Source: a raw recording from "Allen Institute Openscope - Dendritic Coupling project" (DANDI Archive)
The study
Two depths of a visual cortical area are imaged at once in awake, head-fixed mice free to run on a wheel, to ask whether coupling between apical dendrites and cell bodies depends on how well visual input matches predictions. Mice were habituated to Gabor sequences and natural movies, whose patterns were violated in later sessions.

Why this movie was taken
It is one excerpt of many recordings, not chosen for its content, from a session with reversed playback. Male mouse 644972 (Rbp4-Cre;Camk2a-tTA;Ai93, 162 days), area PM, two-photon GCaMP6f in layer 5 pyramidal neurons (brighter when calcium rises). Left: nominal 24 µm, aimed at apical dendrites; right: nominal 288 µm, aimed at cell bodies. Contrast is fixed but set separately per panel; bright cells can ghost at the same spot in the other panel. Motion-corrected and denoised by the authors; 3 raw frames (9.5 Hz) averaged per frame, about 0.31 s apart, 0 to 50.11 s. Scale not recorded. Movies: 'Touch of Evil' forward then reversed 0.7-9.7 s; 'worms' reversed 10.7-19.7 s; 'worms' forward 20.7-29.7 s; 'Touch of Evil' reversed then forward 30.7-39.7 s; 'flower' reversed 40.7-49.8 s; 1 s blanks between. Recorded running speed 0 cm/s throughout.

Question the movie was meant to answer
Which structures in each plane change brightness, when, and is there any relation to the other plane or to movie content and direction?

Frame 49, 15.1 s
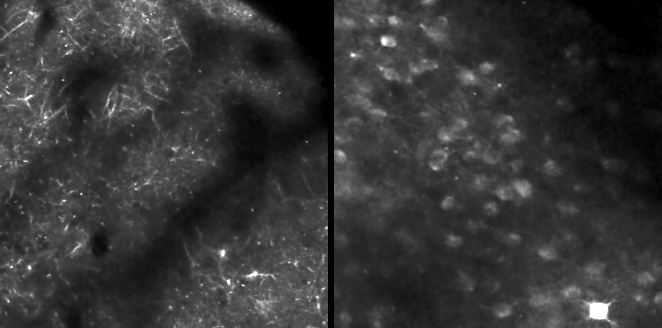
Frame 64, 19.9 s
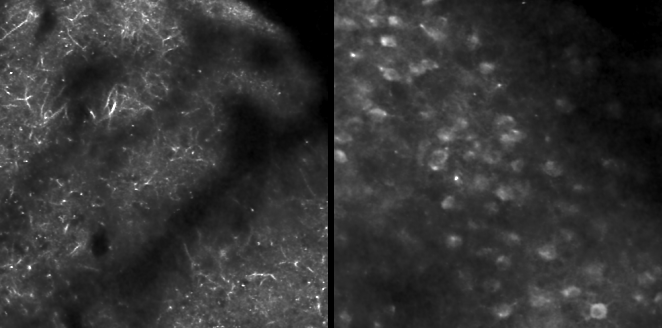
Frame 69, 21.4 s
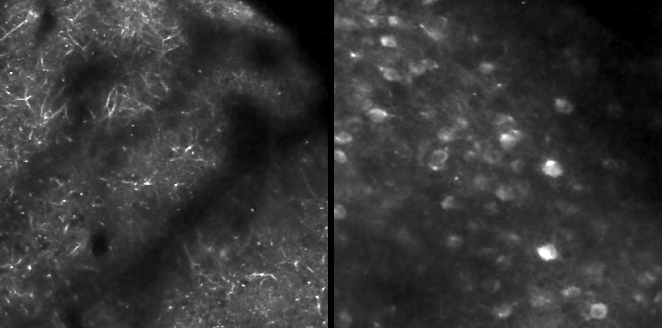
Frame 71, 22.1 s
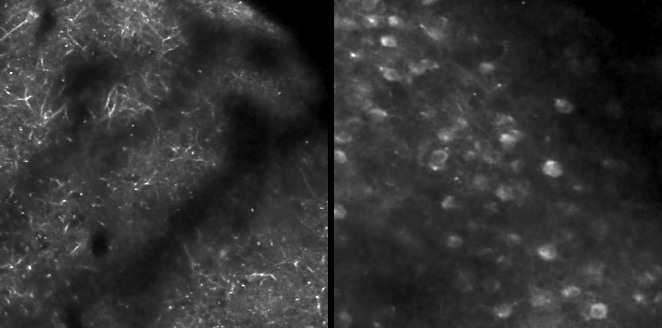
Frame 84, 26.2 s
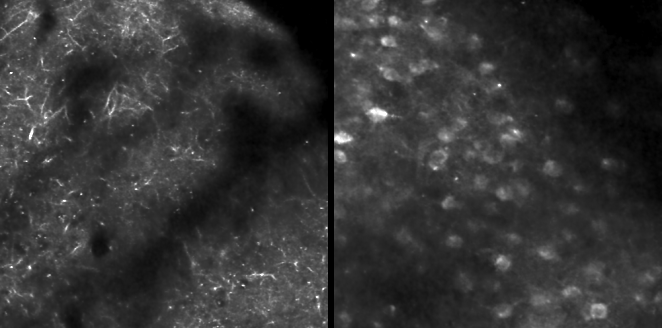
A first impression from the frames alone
The proposed tuft joins the soma at 14.8 and 38.1 s but stays dark in a saturating burst about 2 s after the first, which could be history-dependent uncoupling. Notes and sheets show the shallow structures bright at 14.8-15.1 s and 38.1 s but not at 16.7-17.0 s, although the soma and proximal dendrites again fill. The failure follows a strong joint event by about 2 s, whereas the 38.1 s success follows a long period with only a modest somatic rise. In other work, dendritic sodium-channel inactivation, calcium-channel inactivation and slow GABA-B inhibition can reduce tuft invasion after activity. A recent-history effect is therefore a specific guess beyond 'variable coupling'. Fewer or slower spikes at 16.7 s, or another owner of the tuft, also fit, and display saturation hides the burst size.

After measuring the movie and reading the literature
Nerve-cell burst that skipped its surface branches
One deep nerve cell brightened eight times and its probable surface branches joined in three of them; they stayed dark in one strong burst 1.9 s after a joint one, but that burst was weaker, so this single miss does not show that the branches were tired.

First, what could not be tested: whether recent history changes coupling needs many bursts of known size. This excerpt has one failed large burst in one cell, clipped in display and averaged over 0.31 s, so the history idea is untested rather than refuted.

Layer 5 pyramidal cells carry a tuft of thin branches near the brain surface, where a somatic burst can, but need not, set off a calcium spike. One isolated soma brightened eight times; its probable tuft joined three of eight, and each of the three tuft events had a somatic event. Two of the three large bursts were joint. In the third, at 16.7-17.0 s, three surface pieces that rose about 300 units in the joint bursts (noise 10) did not rise. The failure is real. The pieces probably belong to this cell, the only imaged soma active in both large joint events, but no continuous dendrite is seen.

The reason for invoking history is weakened. The never-clipped skirt of the soma reads 111, 56 and 112, so the failed burst was weaker; decay of unclipped pixels gives a milder difference, 0.69-0.76 of the first. Nor did the nearby dendrites refill evenly: the lower-right one rose 134 and 93 in the joint bursts and 11 in the failed one. A lower-rate train that spread poorly would do this. Francioni et al. report that about 40% of somatic transients in V1 layer 5 cells fade before the tuft, in an amplitude-dependent way (PMC6974354).

Some measurements speak against size alone. Frames 48 and 54 have similar skirts, 64 and 56, but tuft signals of 285 and 17, though frame 48 was still rising. At 6.6 s a small somatic event came with a weak flash of the same tuft pattern, while four other small events had none. Spike pattern or apical input probably matters too; neither was measured.

For history: hits followed longer tuft silence (over 6.6, 8.5, 23.0 s) than most misses (1.9, 4.4, 5.0 s). Against: one very small event missed after 20.5 s, another missed with no known earlier hit, and time since the last somatic event does not sort them. Across 18 selected candidates in six movies, surface pixels responded in 5 of 7 events within 4 s of a hit and 23 of 29 later, though selection favours hits and ownership is uncertain. The same cell had no clear events in another session.

No paper for this dandiset was found. What remains is one more example, in area PM, of a known kind of event; its cause is open.

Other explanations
1. Coincident apical input present in hits and absent in misses, independent of history: about 22%. For: f22 against f5 (somatic rise 181 and 171, tuft 78 and 2). Not testable without voltage or input recordings; overlaps the main explanation.
2. History-dependent suppression after a joint event: about 12%. For: the 1 failure 1.9 s after a hit; f48 and f54 differ at nearly equal skirt; hits came >6.6 (from clip start), 8.5, 23.0 s after the last hit and misses 1.9, 4.4, 5.0 s. Against: a miss at 20.5 s (f114, very small); f5 missed with no known earlier hit; time since the last somatic event does not sort them (hits 5.4, 3.5, 2.5; misses 5.0, 1.9, 18.6, 4.4); the failed burst was weaker; other candidates responded in 5 of 7 early events. A lower-right basal dendrite also failed, so any suppression would not be tuft-only.
3. Tuft of another, out-of-plane neuron: about 4%. All 3 tuft events coincide with this soma, but 3 is few and no continuity is seen.
4. Motion, crosstalk or processing: about 2%; left shifts 0.1 px or less at checked frames, and the pieces lie off the soma.

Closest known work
Nearest: PMC6974354 (Francioni et al. 2019; passages opened), near-simultaneous soma, trunk and tuft calcium imaging of L5 cells in awake V1. Same: tuft branches act together; almost all tuft events have a somatic event; about 40% of somatic events are lost towards the tuft, depending on amplitude and distance, attributed to low-frequency back-propagating spikes; ex vivo distal signals only above 50 Hz. Different: V1, mainly GCaMP6s; no test of time since the last tuft event in the passages read. Left as new: only one further example in PM, and an untested history idea.
PMC10860604 (passages opened): coupling discussed as context-dependent; compartments imaged in different neurons.
PMC8425515 (passages opened): slow GABA-B inhibition can outlast excitation, and long-lasting inhibition of dendritic calcium spikes is cited; not self-history of one cell in vivo.
PMC13537764 (passages opened): no refractory or history effect in passages returned.
PMC3812867 (abstract only): firing above 10 Hz lengthens back-propagation delay; not failure after seconds.

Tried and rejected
Drift (left shifts 0.1 px or less at checked frames). Another imaged soma as owner. Equal-size burst (skirt 0.46; decay 0.69-0.76). Simple size threshold (f22). Soma-position patch as an unclipped ghost gauge (does not scale cleanly). Same cell in another session (no clear events; the first ROI in a check was off the cell). One rec_15985779 candidate (failed leave-one-out). Movie content or direction: too few events to test.
Processing: clipping hid burst size and was partly worked around. Averaging 3 frames (0.31 s) can make unlike bursts look alike in one frame (f48, f54) and hides spike rate. Panel shrinking blurs small structures. The authors' denoising could weaken a very brief flash; it cannot be checked without raw data, but f22, a shorter event, survived. Excerpting limits the history count and leaves history before f1 unknown. None of these readily creates a dark tuft in three separate pieces beside a bright soma.

